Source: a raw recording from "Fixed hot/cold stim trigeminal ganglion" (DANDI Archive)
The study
The authors image neurons of larval zebrafish by two-photon microscopy while flowing water is warmed and cooled in a fixed sequence. They target the trigeminal ganglion, which holds the head's somatosensory neurons; the archive also names the lateral hypothalamus.

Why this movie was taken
It is one of several planes (index 1) from fish 81, 6 days post fertilisation, nac -/-; Elavl3-H2B:GCaMP6s, each with its own run; the collection samples many neurons and fish. Nuclear GCaMP6s brightens as calcium rises. The filename's "vglut" may mean a second label (unconfirmed). The field, aimed at the trigeminal ganglion, may include neighbouring brain and ganglia; nothing is labelled. Single panel, 198 frames, 0-1073 s, 5.4 s averaged per frame, 0.434 µm pixels, smoothed, fixed contrast, no motion or bleaching correction. Brief responses are blurred; sideways or depth shifts can mimic activity. Water temperature, roughly linear between points: 24.5 °C at 0 s, 18.8 at 78, 24.8 at 107, 23.7 at 138, 29.9 at 166-176, 27.9 at 194, 32.9 at 224, 31.8 at 311, 29.9 at 336, 18.6 at 413, 18.0 at 499, 24.4 at 543, 25.1 at 628, 31.2 at 665, 31.3 at 740, 25.7 at 809, 24.3 at 869, 18.8 at 925, 18.2 at 973, 27.6 at 1024, 24.9 at 1054, 29.9 at 1073.

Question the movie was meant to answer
Does nuclear calcium signal change with water temperature, and if so, in which cells and when?

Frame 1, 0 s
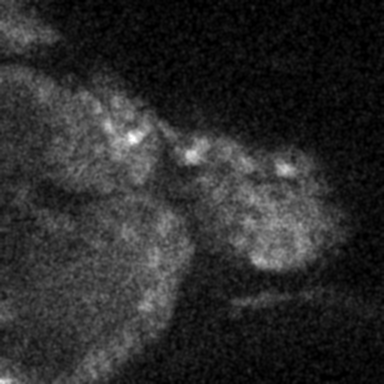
The trigeminal ganglion gathers the cell bodies of neurons that sense touch, chemicals and temperature across the larva's head. Each neuron sends one axon branch into the skin and another into the hindbrain. The compact group of cells set apart from the larger brain lobes by a dark gap probably contains this ganglion, though nothing here labels it. A faint cleft divides it into an upper margin and a larger lower mass. The anterior lateral line ganglion, which serves the water-motion sensors of the head, lies next to the trigeminal ganglion in larvae (PMC5868122), so part of the group, perhaps the lower mass, could belong to it.

In other work on larval zebrafish, some trigeminal neurons were excited by warming and others were suppressed by it or responded to cooling. TRP channels such as TrpV1 contribute to heat sensing. Spiking lets calcium into the soma and on into the nucleus, where H2B-GCaMP6s reports it slowly, so signals lag behind and outlast the firing.

The water starts at 24.5 °C and is about to cool to 18.8 °C, which tests for cooling-excited cells and for loss of any warm-driven tone. At this starting point most nuclei hold modest signal, while a few small groups stand out: two along the ganglion's upper margin, one at the adjacent brain edge, and dimmer nuclei at the ganglion's lower border. These cells may have higher resting calcium or recent firing, but stronger expression or better focus would look the same, so a single frame cannot identify temperature responders.

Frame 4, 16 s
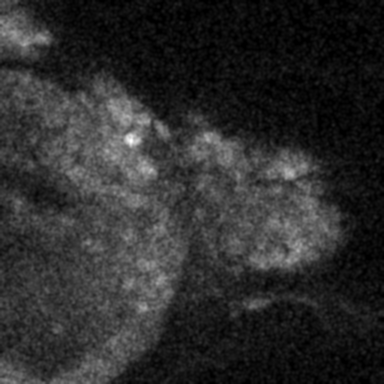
Over these 16 s the water cools by only about 1 °C, to roughly 23.3 °C, and the tissue is changing depth in the focal plane, so no temperature response can be read yet. The bright nucleus at the ganglion's upper margin nearest the brain is gone by 5 s, and its counterpart on the outer part of that margin has dimmed, while the bright nucleus at the brain edge persists throughout.

Losing warm-driven firing could in principle darken ganglion cells. However, nuclear calcium and GCaMP6s usually clear over several seconds or more, so a near-complete loss within one frame fits a cell leaving focus better. Supporting this, the cleft between the brain lobes narrows, the brain's lateral outline changes, different nuclei appear along it, and the thin strand below the ganglion changes shape. The ganglion's interior also looks somewhat dimmer, but the same shift could explain that. The persistent brain-edge cell probably has steadily high calcium or strong expression.

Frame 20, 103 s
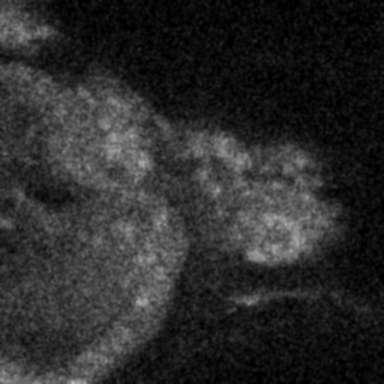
Cooling probably raises calcium in a few cells while most neurons change little. As the water falls from about 23 to 19 °C, the already bright brain-edge nucleus brightens further from about 38 s, and a nucleus on the ganglion's outer upper margin rises from about 49 s (22 °C) and stays strong through 82 s. An elongated nucleus between brain and ganglion climbs more slowly over the same period. The tissue barely moves over that stretch, so cooling-driven firing, or release from warm-driven inhibition in the brain cell, explains the selective rise better than depth drift alone.

A small brain cluster deeper to the edge cell lights up late in the cooling, from about 65 s, peaks at 76-82 s and has faded by 93 s. It could be a delayed downstream response. In a neighbouring plane of this fish, recorded in a separate run, a deep brain spot also lit at 70-87 s, which makes chance less likely.

The two brightest nuclei hold through 82 s, weaken as rewarming starts and are lost by 103 s, near 24 °C. However, the tissue slides about 3 µm between 82 and 103 s and the ganglion's nuclei rearrange, so refocusing contributes and their calcium decay cannot be timed. The brain-edge cell's climb weakens my earlier reading of steadily high calcium; repeat cooling will test both cells.

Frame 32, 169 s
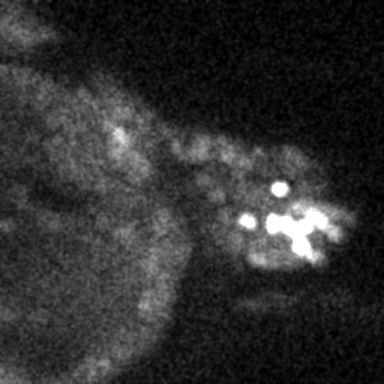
A shared burst of calcium now appears in a subset of the ganglion's neurons near the top of the warming ramp. The group stays quiet through rewarming to about 25 °C and is still quiet at 163 s, near 29.6 °C. By 169 s, at 29.9 °C, a cluster in its outer, lower half and two isolated nuclei have saturated H2B-GCaMP6s, while the upper margin stays dim. A heat sensor could explain this selectivity; in other work, zebrafish TrpV1 opens above about 25 °C. However, in a neighbouring plane of this fish, recorded in a separate run, what is probably the same group also flashed at 16-27 s, near 24 °C, before any warming. Mechanosensory input, perhaps from struggling that heat makes likelier, is therefore at least as good an explanation, and no threshold can be read.

The strand below has faded and the tissue has slid by 1-2 µm, so depth shifted too, perhaps because the larva moved. That could have brought active cells into view, but refocusing alone hardly explains such intensity.

A second brain-edge nucleus, above the one that brightened during cooling, lights at 125-136 s in water near 24 °C and has faded by 147 s. The earlier cell stays low, so this is a different cell and its cause is open. A deeper brain spot at 169 s may be downstream or refocused.

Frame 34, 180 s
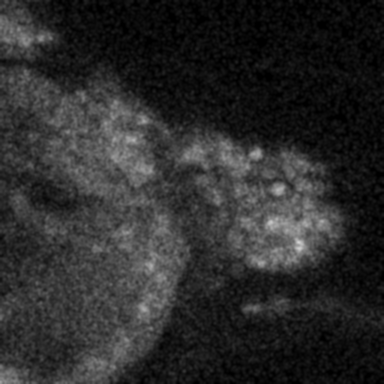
The shared burst is ending, and calcium in these neurons is probably clearing although the water is still warm. At a steady 29.9 °C, the cluster and both isolated nuclei weaken only modestly from 169 to 174 s. By 180 s most of that signal has gone, with the water at about 29.5 °C, but the upper isolated nucleus and parts of the cluster remain dimly in place above their resting level.

The upper isolated nucleus falls as it would with a time constant of about 5 s or less, which suits GCaMP6s, whose decay takes seconds (PMC10423815). A brief volley that stopped near 174 s would therefore leave what is seen here, and cooling of half a degree need not have ended it. Adaptation, or the end of a bout of struggling or touch, could have done so.

Tissue movement adds to the loss: between 174 and 180 s the brain's texture changes more than is usual between frames, a nucleus on the ganglion's upper margin comes into view, and the deeper brain spot breaks into fainter texture. How fast each cell stopped firing therefore cannot be read from this one step.

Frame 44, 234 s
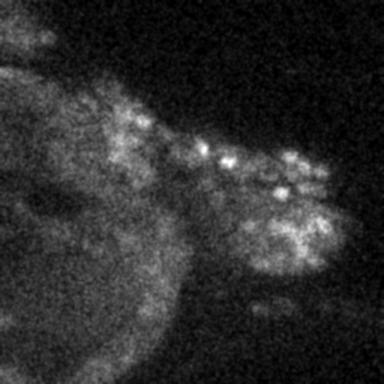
Renewed heating brings back the burst group and probably drives other, upper-margin neurons more steadily. The outer, lower cluster and two isolated nuclei are quiet at 207 s, near 30.4 °C, then shine at 212-218 s, at 31.5 to 32.3 °C, in the same arrangement as at 169 s. They fall near background at 223 s, when the water is hotter, then partly return by 234 s. Falls of this kind fit calcium clearing over several seconds between short bursts, although some tissue movement continues.

Several upper-margin nuclei, dim at 169 s, behave differently: the pair nearest the brain and an outer one near the very edge brighten at 212-218 s and stay bright through 223-234 s while the burst group falls and returns. They may carry a warm signal with a higher threshold or slower build-up, but a slow change of plane during heating could also reveal them.

Earlier, as the water dips to about 28 °C, an outer nucleus just below the upper margin brightens at 185-196 s and has faded by 207 s. It is not the cell that rose during the first cooling. The lower brain-edge nucleus that did rise then is bright again at 185-196 s, peaking at 191 s, which fits cooling excitation in that cell, though the episode is short.

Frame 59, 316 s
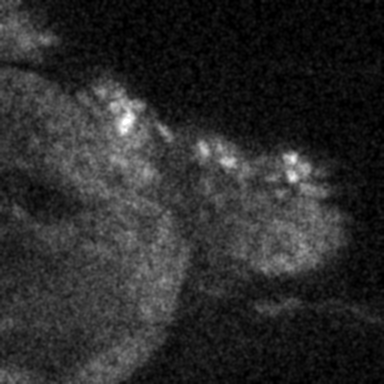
The burst group fires repeatedly through the hot plateau, in separate brief episodes. After the partial burst at 234 s, the outer, lower cluster and the isolated nucleus above it fall to background by 245 s, saturate at 251 s, near 32 °C, and are back at background by 261 s. They flash again at 267 s and, more weakly and mainly in the outer cells and the isolated nucleus, at 300 s, with quiet gaps up to 316 s. The temperature stays between about 31.4 and 32.6 °C, so warming cannot be the trigger for each one. The brain and the unresponsive parts of the ganglion look no more different in these frames than in their neighbours, so real calcium episodes are much likelier than refocusing. Intermittent channel activity could time them, but such synchrony also fits bouts of heat-provoked struggling that excite mechanosensory neurons.

The upper-margin pair nearest the brain stays above its level before heating throughout, though its strength varies: bright at 234 s, weaker at 261 s and strongest at 283-300 s. An outer upper-margin nucleus is bright for most of the plateau too. This looks like a sustained, fluctuating warm signal, although a slow change of plane during heating could contribute. Brain-edge nuclei brighten by 261-278 s, well before cooling begins.

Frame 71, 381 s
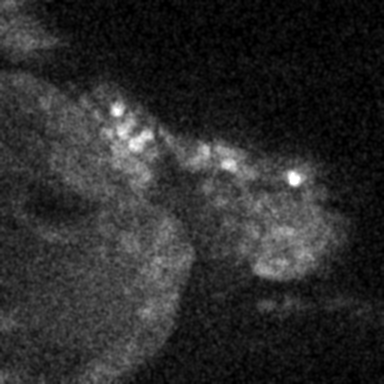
The burst cluster fires another shared episode, this time as the water cools. At 327 s, near 30.6 °C, the outer, lower ganglion neurons and the isolated nucleus above them brighten strongly within one frame. By 332 s they are back near background. The upper margin, brain edge and strand look much the same before, during and after, so real calcium entry and clearance explain this better than refocusing. Rising temperature is therefore not needed: brief bursts in warm water could come from self-touch, struggling or other mechanosensory input, though a heat sensor may make them likelier.

Steeper cooling probably adds drive to another cell. The outer upper-margin nucleus at the position of the first cooling's responder was already moderately bright in the hot water; it brightens further from about 343 s (29 °C) and is saturated through 381 s (about 23 °C), while its upper neighbour, bright in the heat, fades by 349 s. Two overlapping cells, one warm-active and one cooling-excited, could produce this mixture. The pair nearer the brain peaks at 359-365 s then weakens, so its activity outlasts the hottest water. The lower brain-edge nucleus also climbs from about 338 s, as in the first cooling, and others appear near it, but that edge and the adjacent brain outline shift, so refocusing could contribute.

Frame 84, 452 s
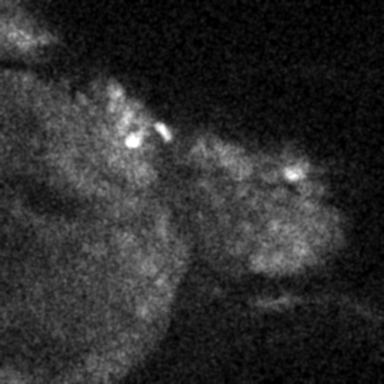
Cold-related activity continues into steady cold. While the water falls from about 23 to 18.6 °C and then stays near 18 °C, the outer upper-margin nucleus holds strong, slightly weaker signal through 452 s, so it does not simply report that temperature is falling. A nucleus in the middle of that margin is bright through 403 s and fades from 409 to 436 s as cooling ends. It belongs to the pair that was already bright in the heat, so slow clearing of a warm-linked or mixed signal is as likely as a cooling response.

At the brain edge, the uppermost nucleus fades after 387 s, while the lower one, which also brightened in the first cooling, reaches saturation by about 419-425 s and stays there. An elongated nucleus between brain and ganglion climbs gradually from about 409 s to strong signal by 447 s, as it did more weakly in the first cooling, perhaps through accumulating calcium during prolonged firing. However, the strand sharpens and tissue outlines shift slowly, so drift into focus could contribute. A deeper brain group lights at 414-436 s and fades by 441 s. It resembles the cluster that lit near the end of the first cooling, so a delayed cold response is plausible.

The burst-firing ganglion cluster stays quiet in the cold, consistent with warmth favouring its bursts.

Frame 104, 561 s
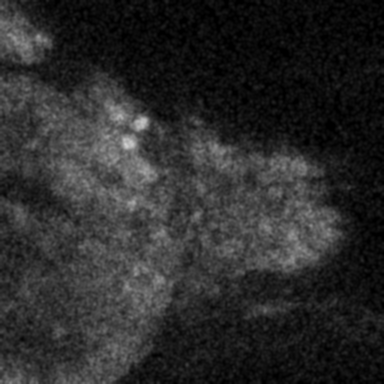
Cold-associated firing probably wanes and then shuts off as the water rewarms. The ganglion's outer upper-margin nucleus holds through about 468 s, dims while the water stays near 18 °C, is faint by 507 s (about 19 °C) and no longer stands out at 523 s (about 21 °C). Slow adaptation to cold, followed by loss of cold drive, fits this course. The elongated nucleus between brain and ganglion weakens only slightly until about 507 s, then falls steeply through 517-545 s as rewarming speeds up. This decline suggests calcium clearing as firing slows, although later shifts in the strand and cleft mean drift may contribute.

The lower brain-edge nucleus, strong through the cold, declines alongside the ganglion neuron and is much weaker by 517-523 s, which supports a cold-linked signal in the brain. It then flickers at moderate strength through 534-561 s, near 24 °C, so temperature is not its only influence. An upper brain-edge nucleus behaves differently: it brightens by 463-468 s, without a temperature step, and stays strong through 523 s before weakening. Spontaneous or motor-related activity, or refocusing, is likelier than simple cold coding for that cell. The deeper brain group lights once more at 463-468 s in steady cold.

The burst-firing ganglion cluster stays quiet, so rewarming to 24.5 °C has not visibly triggered it.

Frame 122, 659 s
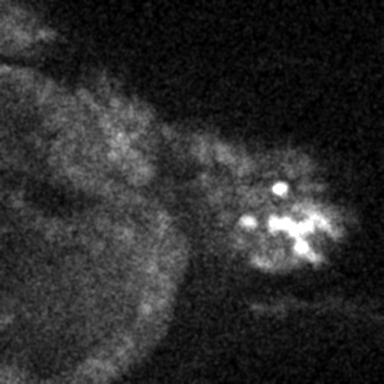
Rapid warming brings back the ganglion's shared burst, which supports a role for heat. The outer, lower neurons and both isolated nuclei stay near background through about 65 s near 25 °C, and still at 654 s, when the water is near 29.9 °C. By 659 s, at about 30.6 °C, H2B-GCaMP6s in many of them is saturated, in the arrangement of earlier bursts. Upper-margin nuclei and the brain outline hardly change, so calcium entry into a subset explains this far better than refocusing.

These neurons could share a heat-gated channel that depolarises them together. Equally, struggling provoked by heat could synchronise mechanosensory neurons, including any that belong to the neighbouring anterior lateral line ganglion, whose neurons respond to water movement (PMC10423815). In a neighbouring plane of this fish, probably the same group burst at almost the same point in this warming but also, on other occasions, near 24-25 °C, which argues against a heat threshold acting alone. No comparable brain response appears in this plane.

At the brain edge, the lower nucleus is much weaker by 577 s and back at background by 605 s, while the upper one fades gradually between 577 and 643 s in nearly constant-temperature water, probably as earlier activity wanes.

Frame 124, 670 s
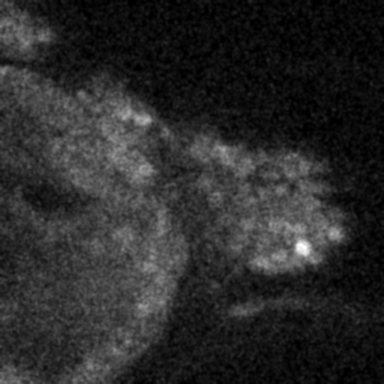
The ganglion's shared burst ends while the water is still warming, so these neurons do not report hot temperature continuously. By 664 s, near 31 °C, the saturated outer, lower cluster and the isolated nucleus nearer the upper margin have fallen close to background, leaving faint signal in place, while the other isolated nucleus is essentially lost. The strand and lower ganglion border hardly change, which supports a true fall in calcium. A volley lasting only a few seconds, followed by indicator decay over about 4 s, would leave such faint remnants; its end could reflect adaptation, channel desensitisation or simply the end of a brief trigger such as struggling or touch.

At 670 s, at about 31 °C, one neuron in the cluster's lower part brightens again, and an outer-edge neuron rises weakly, while the rest stay dim. This probably means individual cells can fire in sustained heat without the shared burst. However, the strand has shifted and brain-edge nuclei have brightened, so refocusing onto cells still holding calcium remains possible.

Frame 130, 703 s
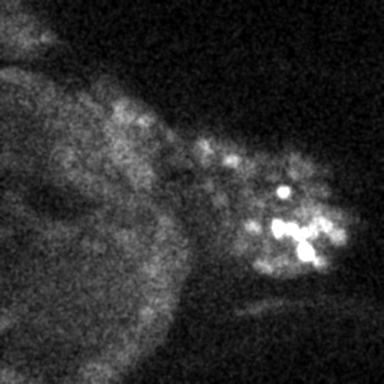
In steady heat, the ganglion's burst-firing neurons fire in repeated shared episodes, so rising temperature is not needed for each one. The water holds near 31.2 °C throughout. The lone bright neuron in the lower cluster is lost by 675 s, and the group stays dim through 686 s. At 692 s the cluster and the isolated nucleus above it brighten moderately, largely fade by 697 s, then saturate by 703 s, with the lower neuron seen at 670 s among the brightest.

This recovery at constant temperature shows that any adaptation or desensitisation after the last burst is short-lived. Warmth may raise excitability while struggling, self-touch or other mechanical input triggers each episode.

At 703 s two upper-margin nuclei nearest the brain also appear. They were bright during the first hot plateau, so this may be a slow warm response that needs tens of seconds to build up at 31 °C, although a gradual change of plane could reveal them too. The unresponsive tissue in this frame is otherwise about as similar to its neighbours as usual, so continuously active cells moving in and out of the plane are an unlikely explanation for the bursts. The brain shows no comparable burst.

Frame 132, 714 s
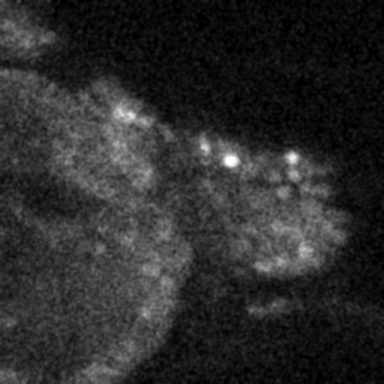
The ganglion's burst-firing neurons end this episode as their calcium clears, some later than others. The water stays near 31.3 °C, so no temperature drop switches them off. By 708 s the outer-edge neurons have dimmed clearly and the isolated nucleus above the cluster slightly, while the cluster's innermost cell and the lower neuron are still saturated. Those two probably fired more strongly or stopped later, although saturation hides any early decline.

By 714 s both have dropped to faint signal in place. The isolated nucleus falls with a time constant of no more than about 4 s, as it did after earlier bursts, so the end of firing plus indicator decay can account for the change without the cells leaving focus. A small tissue shift cannot be excluded.

As the burst ends, upper-margin neurons are rising: one nearer the brain, already brightening from 703 s, reaches its strongest signal, and an outer one near the very edge appears at 714 s. The outer one lies several micrometres above the cold-associated cell and was bright during the first hot plateau, so it is a separate, warm-associated neuron. Its late appearance suggests a slow response to sustained heat, or gradual drift of the plane.

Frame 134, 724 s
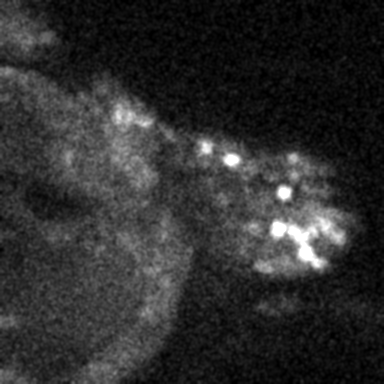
The ganglion's burst-firing neurons fire together again in steady heat, since the water stays near 31.3 °C. Through 719 s the outer, lower cluster and the isolated nucleus above it remain dim in place. By 724 s both have brightened strongly, including the innermost cell and the lower neuron that dimmed last in the previous episode, and outer-edge neurons brighten less. The isolated nucleus was faintly visible beforehand, the upper-margin pair nearest the brain keeps its position, and the unresponsive tissue matches its neighbouring frames, so a surge of calcium explains this far better than refocusing. Recurrence after about 20 s suggests that heat keeps these cells excitable while intermittent channel activity, struggling or self-touch sets the timing.

The outer upper-margin, warm-associated nucleus dims as the cluster lights, while the pair stays bright. The margin's sustained activity therefore follows a different course from the bursts, which suggests separate neuron types or even separate ganglia. The brain shows no matching burst in this plane.

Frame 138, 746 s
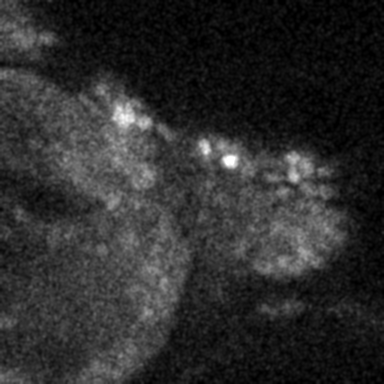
The burst-firing ganglion neurons fire once more as cooling is about to start. In water near 31.3 °C, the outer, lower cluster and the isolated nucleus above it fall to dim signal by 730 s and stay mostly low at 735 s, though the innermost cell is already rising. They return together at 741 s, less brightly than at 724 s, and are near background by 746 s. The water has cooled only to about 31 °C by then, and earlier losses came in steady heat, so cooling need not have ended this one.

The falls after 724 and 741 s both fit decay with a time constant of about 3 s, and the surrounding tissue does not change more than usual, so short bursts followed by calcium clearance are the likeliest account. The upper-margin pair nearest the brain stays bright throughout, with the brighter of the two nearly steady, which also argues against a shift of the whole field. Heat-provoked struggling or another intermittent trigger could set the roughly 20 s spacing, but a few episodes do not establish a firing rhythm.

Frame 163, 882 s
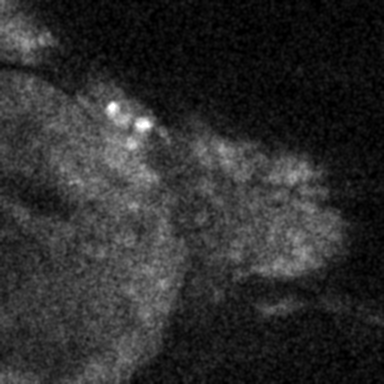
As the water cools from 31 °C, the ganglion's warm-linked activity dies away and brain-edge neurons become brighter. The burst cluster and its isolated nucleus fire one last strong shared episode at 757 s, when the water has already cooled to 30.4 °C, and are quiet by 763 s. At 790-817 s, between 27 and 25.5 °C, some of the cluster, mainly its innermost cells, glows moderately with little signal in the isolated nucleus, then quiets. This weaker activity shows that these cells can be active below 28 °C.

The upper-margin pair nearest the brain is still bright at 768 s (29.7 °C), weakens through 790-817 s and merges into background by 861 s. This slow fade suits nuclear calcium clearing as warm drive falls away, though gradual drift remains possible. At the position of the cold-associated cell, an outer upper-margin nucleus, already moderately bright in the heat, strengthens at 790-822 s (27 to 25.4 °C), then fades by 861 s as cooling slows. If it is the same cell, this supports a response to falling temperature.

At the brain edge, the uppermost nucleus brightens by 806-817 s and a second one by 850-855 s; both persist at 882 s. The second rises in nearly stable water around 24.5-25 °C, so simple cooling drive is unlikely. The lower, cold-linked nucleus rises more modestly from about 817 s.

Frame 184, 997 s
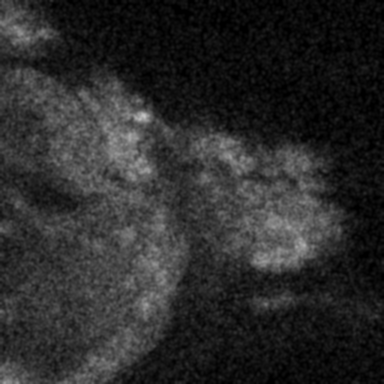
A cooling-excited neuron in the ganglion's outer upper margin responds in a third cooling ramp. It is inconspicuous at 882 s (23 °C), brightens from 893 s, is strong by 899-904 s (21 °C) and stays strong through 926 s, while its neighbours and the strand barely change, making refocusing unlikely. It weakens only slightly from 931 to 970 s in steady cold near 18.5 °C, then falls steeply at 980-991 s as rewarming begins and is lost by 997 s (23.8 °C). This course fits a mainly sustained cold signal with slight adaptation and rapid loss of cold drive, although a small tissue shift may exaggerate the final loss. The burst-firing cluster stays quiet.

The lower brain-edge nucleus strengthens from about 893 s, stays bright through 959 s and fades during rewarming, as in both earlier coolings, so it is probably cold-linked too. An upper one dims by 904 s but returns by 959 s and peaks around 975-980 s, so cold alone does not explain that cell.

A deeper brain group lights at 915-931 s, more weakly than before, and has faded by 942 s. A deep group also lit near the end of both earlier coolings, so a delayed downstream cold response is plausible, if these are the same cells.

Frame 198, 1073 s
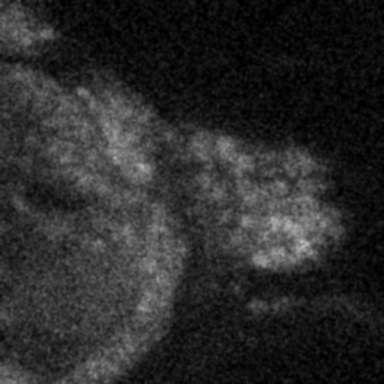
The ganglion's burst-firing neurons may begin to regain calcium as the final warming reaches 29.9 °C, but the recording ends before any full burst. Their outer, lower cluster stays near background through the brief peak of 27.6 °C at 1024 s and the dip to about 25 °C. It is still only weakly patterned at 1062-1068 s (26-28 °C), then brightens modestly at 1073 s. This agrees with earlier warm-ups, when the cluster was quiet up to 29.6-29.9 °C and saturated in the next frame. However, nuclear lag hides any true threshold, the tissue is sliding during this ramp, and in a neighbouring plane of this fish probably the same group flashed at 996 s, near 25 °C, so temperature alone does not set the timing.

The ganglion's outer upper-margin, cold-associated neuron does not return during the dip. That cooling is smaller and stays warmer than the ones that drove it most strongly.

At the brain edge, the upper nucleus is lost by 1008 s, returns by 1035-1051 s and fades by 1073 s. The lower, usually cold-linked nucleus reappears briefly at 1019-1024 s, at the warm peak, when the ganglion's internal cleft also blurs. Spontaneous activity or tissue movement probably explains that flash, and it shows that this cell is not a pure cold reporter.

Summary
The cells beside the brain show at least three kinds of activity, reported late by H2B-GCaMP6s. A cluster in the outer, lower half of the ganglion, with isolated nuclei nearby, brightened in brief shared bursts in warm water: 169-174 s, 212-218 s, 234 s, 251 s, 267 s, 300 s (weak), 327 s (already cooling), 659 s, 692 s, 703-708 s, 724 s, 741 s and 757 s. It stayed quiet in all three cold periods and at 24-25 °C in this run. Each burst decayed as calcium clearing over a few seconds would, and surrounding tissue usually did not change with it. Heat seems to make bursts likelier without being required: in a neighbouring plane of the same fish, probably the same group also flashed near 24-25 °C. It may therefore be mechanosensory, and could even belong to the adjoining anterior lateral line ganglion (PMC5868122).

Upper-margin neurons changed more slowly. A pair nearest the brain and an outer nucleus were active through much of both hot plateaus. Another outer neuron was strongest in cooling and cold, at 49-87 s, 343-496 s and 893-980 s, but its position was also moderately bright in the heat. A lower brain-edge nucleus was strong in every cooling. Most other nuclei changed little. The tissue slid by up to about 3 µm, mainly while temperature was changing, so some appearances and losses are not calcium changes.

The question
Yes, in a minority of cells. Cold association is clearest in one outer upper-margin ganglion neuron (882-997 s) and in the lower brain-edge nucleus, whose signal ran opposite to temperature (correlation about -0.8) here and in a matching nucleus of the neighbouring plane. Sustained warm association is likely in a few upper-margin neurons, but the plane drifted over the same periods. The burst cluster is heat-associated in this run, as shown by its quiet at 654 s (29.9 °C) and saturation at 659 s (30.6 °C), but the 327 and 757 s bursts during cooling, the gaps in steady heat and the neighbouring plane's bursts near 24 °C show that temperature alone does not set its activity. Saturation, nuclear lag and uncorrected movement prevent thresholds and reliable cell identity across trials.

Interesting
1. The burst neurons rose and fell together in nearly constant heat. They may share a mechanical trigger such as struggling, self-touch or water movement, or synchronised channel activity. Lateral line origin is only a guess, and motor commands are known to silence some lateral line hair cells (PMC6947483). I am confident of shared calcium episodes, but not of their cause. Tail tracking, paralysis, a lateral line marker and hair-cell ablation would separate these; TRP-channel mutants would test a heat sensor.

2. The cold-associated neuron dimmed partly in steady cold near 18 °C, more in the second cooling than the third, and shut off on rewarming. It may signal cold with slow adaptation. Its glow in the heat could be a second, overlapping cell. Confidence is moderate. Long cold holds, different cooling rates and volumetric imaging would test this.

3. Deeper brain nuclei lit late in each cooling (65-87 s, 414-436 s, 915-931 s), and a similar group did so in the neighbouring plane. They could be delayed targets of cold input. Confidence is moderate for the timing and low for the cause. Registered repeat trials, with and without trigeminal ablation, would test dependence on the ganglion.

